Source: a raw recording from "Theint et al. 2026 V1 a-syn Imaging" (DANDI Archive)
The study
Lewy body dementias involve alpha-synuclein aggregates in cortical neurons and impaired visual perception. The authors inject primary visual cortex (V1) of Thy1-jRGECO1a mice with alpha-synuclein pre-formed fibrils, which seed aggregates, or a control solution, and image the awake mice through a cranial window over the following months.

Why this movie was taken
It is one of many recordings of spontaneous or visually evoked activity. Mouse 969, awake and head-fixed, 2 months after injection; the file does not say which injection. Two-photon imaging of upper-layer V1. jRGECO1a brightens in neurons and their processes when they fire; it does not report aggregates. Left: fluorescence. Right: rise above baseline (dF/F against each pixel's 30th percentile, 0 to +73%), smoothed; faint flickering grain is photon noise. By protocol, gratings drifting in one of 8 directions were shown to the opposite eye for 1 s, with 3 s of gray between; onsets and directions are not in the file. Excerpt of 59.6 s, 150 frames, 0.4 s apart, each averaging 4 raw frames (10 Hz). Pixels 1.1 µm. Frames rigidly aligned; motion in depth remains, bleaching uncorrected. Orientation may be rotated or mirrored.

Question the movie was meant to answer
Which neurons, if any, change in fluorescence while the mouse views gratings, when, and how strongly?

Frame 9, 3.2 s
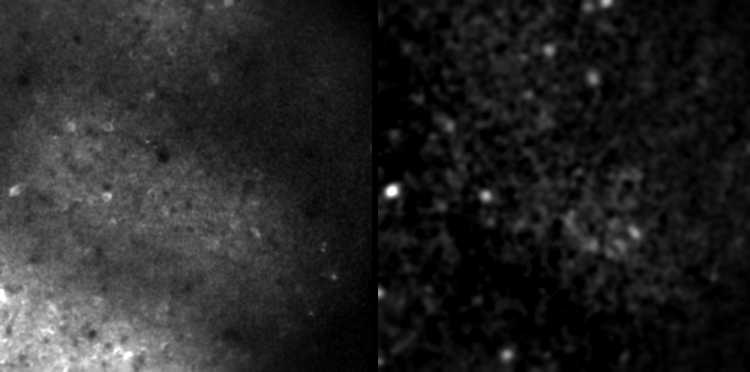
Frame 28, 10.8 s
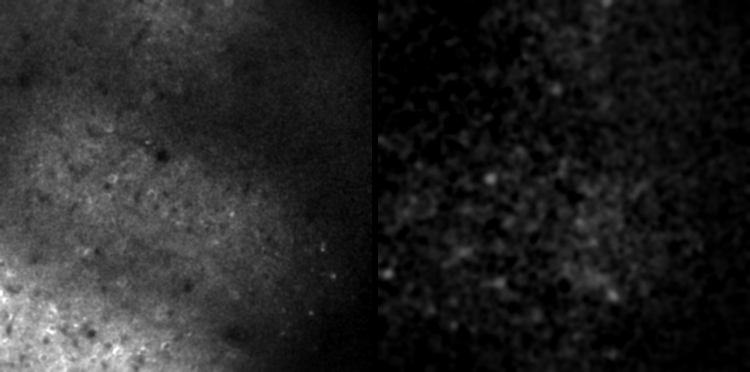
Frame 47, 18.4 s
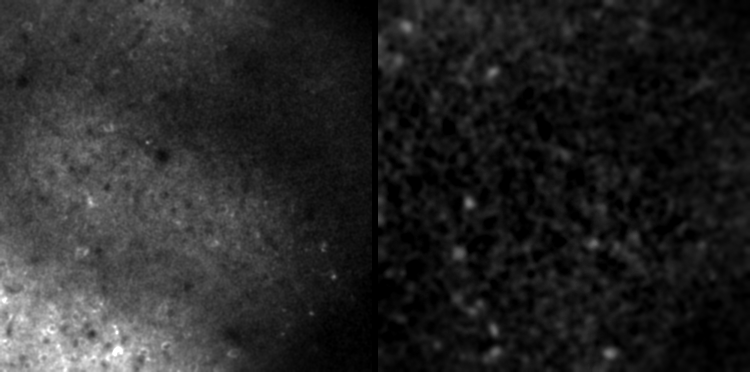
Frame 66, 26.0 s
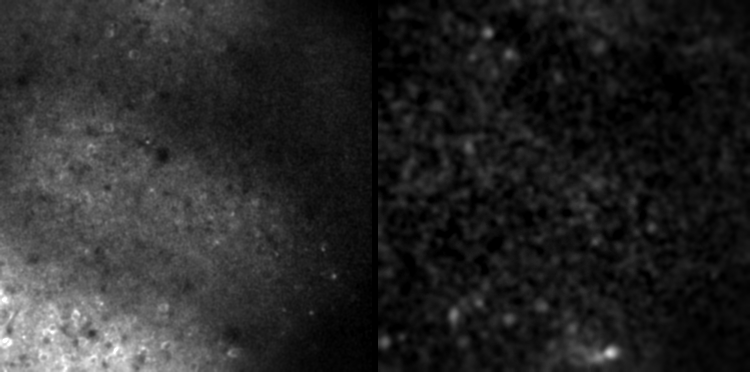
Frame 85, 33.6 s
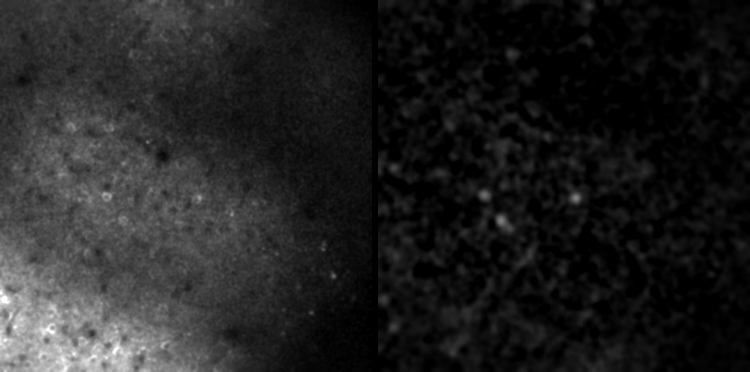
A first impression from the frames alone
A fixed pyramidal ensemble returns on a few cycles, at the same late phase each time. Seen: the same subset lights at 15.2, 31.2 and 55.2 s, with partial versions at 3.2 and 43.2 to 43.6 s, each about 1.2 s after a beat. That is three full and two partial recurrences in 15 cycles. Established: many V1 cells prefer an orientation. Inference: if both directions of one orientation recruit the group, 2 of 8 directions would predict about 3.75 cycles in 15, which suits the count. The late phase is harder to explain, because simple drift responses should start near onset. An offset response or an internally generated assembly would also fit.

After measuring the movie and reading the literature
Cell group fires after gratings, whatever their direction
In one mouse's visual cortex the same handful of neurons lit up together on three of fifteen picture cycles, and partly on two more, at about the time the moving stripes should have vanished, and apparently not because of which way the stripes moved.

The first reader saw a fixed group of neurons return on a few stimulus cycles, always late in the cycle. The pixels bear this out for three events and, more softly, two more. At 15.2, 31.2 and 55.2 s, seven to nine of nine core somata brighten; at 3.2 and 43.2-43.6 s, four do; on the other ten cycles, at most two. A template from any two full events finds the third as its best match, and shared membership exceeds shuffles that preserve each cell's and each cycle's activity (p=0.005).

Processing is an unlikely cause. Averaging four raw frames blurs timing to 0.4 s but cannot make separate cells return together; the traces come from the fluorescence panel, not the baseline-scaled one; alignment is good at these frames and the worst motion shows no such pattern. The 60 s excerpt does limit the counts.

The reader's main inference was a shared orientation. No direction log exists, so this could only be tested indirectly. In three of five grating movies the population response clearly repeats every eight cycles, in a fourth weakly, and not in the spontaneous movie. I infer a fixed order of eight directions. Here one control cell responds on cycles 1, 3, 6 and again on 9, 11, 14, for about one second from 2.0 s, which puts offset near 3.0 s.

The ensemble does not follow that order. Its five cycles take five of eight positions, and at the four repeats inside the clip 0, 0, 1 and 2 of nine cells respond, against 4, 9, 4 and 7. Reliable direction tuning is therefore disfavoured, but random hits would often look the same (41%), two cells do respond weakly at repeats, and only two full events have a repeat to test. Eight of nine cells are silent while the grating is on.

The phase preference of the three full events has p=0.01, judged after the fact, and weak matches occur off phase. In the same mouse a month later, four cells return at one phase on three cycles, also without a consistent eight-cycle repeat, but that movie's clock is weak. Two other clocked movies are negative.

What is seen is the recurrence and its timing. The cause is untested: an unreliable offset response, an internal assembly released after the grating, or running or eye movement, which global fluorescence on those cycles leaves open. Recurring V1 ensembles and interstimulus-tuned cells are already published (PMC8376248), as are late rebound responses (PMC4537103). The source paper could not be opened. This is a modest instance of a known phenomenon and says nothing about alpha-synuclein.

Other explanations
1. Shared orientation or direction tuning (first reader's main inference), about 12%. For: 5 of 15 suits the count; misses are common in L2/3; two cells respond weakly at repeats. Against: one orientation fills two of eight positions, the hits fill five (full events three), and 0 of 4 repeats bring back the group while the control cell matches on 3 of 3 pairs. Survives if the order is not fixed.
2. Unreliable offset response to any grating (inside the best class), about 25%. For: starts about 0.2 s after inferred offset. Against: on 10 of 15 cycles at most 2 of 9 cells respond.
3. Internal assembly released after the grating (inside the best class), about 25%. For: same members, variable composition, weak off-phase matches, recurring groups in the spontaneous movie (another mouse). Against: strong events prefer one phase.
4. Arousal, running or eye movement (inside the best class), about 15%. For: late global fluorescence follows the ensemble score (r=0.83); masked image correlation is slightly low on those cycles (0.840-0.853 against 0.864; p=0.13 against random frames). Against: nothing recorded either way.
5. Motion or focus artefact, about 3%. Against: residual shift at most 0.2 px, calcium-like decay, visible soma rings, and no core rise in the worst motion frames, 44.4-46.0 s (mean 0.10 to -0.07).
6. Chance for the phase preference, about 5%. Co-activation itself beats its nulls.
7. Pathology effect: cannot be judged, injection unknown.

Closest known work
Nearest: PMC8376248 (opened by passages; Long-term stability of cortical ensembles). Same: recurring L2/3 ensembles in awake mouse V1, spontaneous and grating-evoked, with neurons labelled as tuned to interstimulus periods or to locomotion. Differs: GCaMP6, a single orientation, 50 repeats. What is left as new is only the combination: a group confined mainly to just after the grating and not following a repeating 8-direction order, in one clip.
- PMC11015011 (opened by passages): onsembles and offsembles. Same: V1 ensembles with inactivated neurons during stimuli. Differs: orientation selective; post-offset firing not described in the passages read.
- PMC4537103 (opened by passages): late second V1 response after a grating flash. Differs: it reactivates cells the flash had driven, whereas 8 of 9 here were silent during the grating.
- PMC9197391 (abstract opening only): ensembles as co-active groups in spontaneous and evoked activity.

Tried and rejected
Measurements that went against the reading or were uninformative:
- Exhaustive five-trial correlation search: quiet trials matched each other as well (0.601 against 0.595).
- Core-cell trial shuffle: p=0.13, low power.
- Rayleigh scan of all onsets: no 4.0 s peak (R=0.08), so most cells are not tightly locked to the cycle.
- Random placement of five hits gives no 8-cycle pair 41% of the time and five distinct positions 41% of the time.
- Late-window recurrence negative in mouse 408 (p=0.056) and mouse 969 at 4 months (p=0.15).
- 3-month group, (218,326), (50,205), (297,234), (123,209): cycles 3, 6, 8 and weakly 0 on its own count. Repeats 3 to 11 and 6 to 14 fail, but 0 to 8 agrees (0.23, 0.67); lag-8 r=-0.04. It also has an off-phase event at 5.6 s.
- Same-field registration across months failed. Neuropil lag-8: no peak in main. First script stopped on a library error and was rerun.

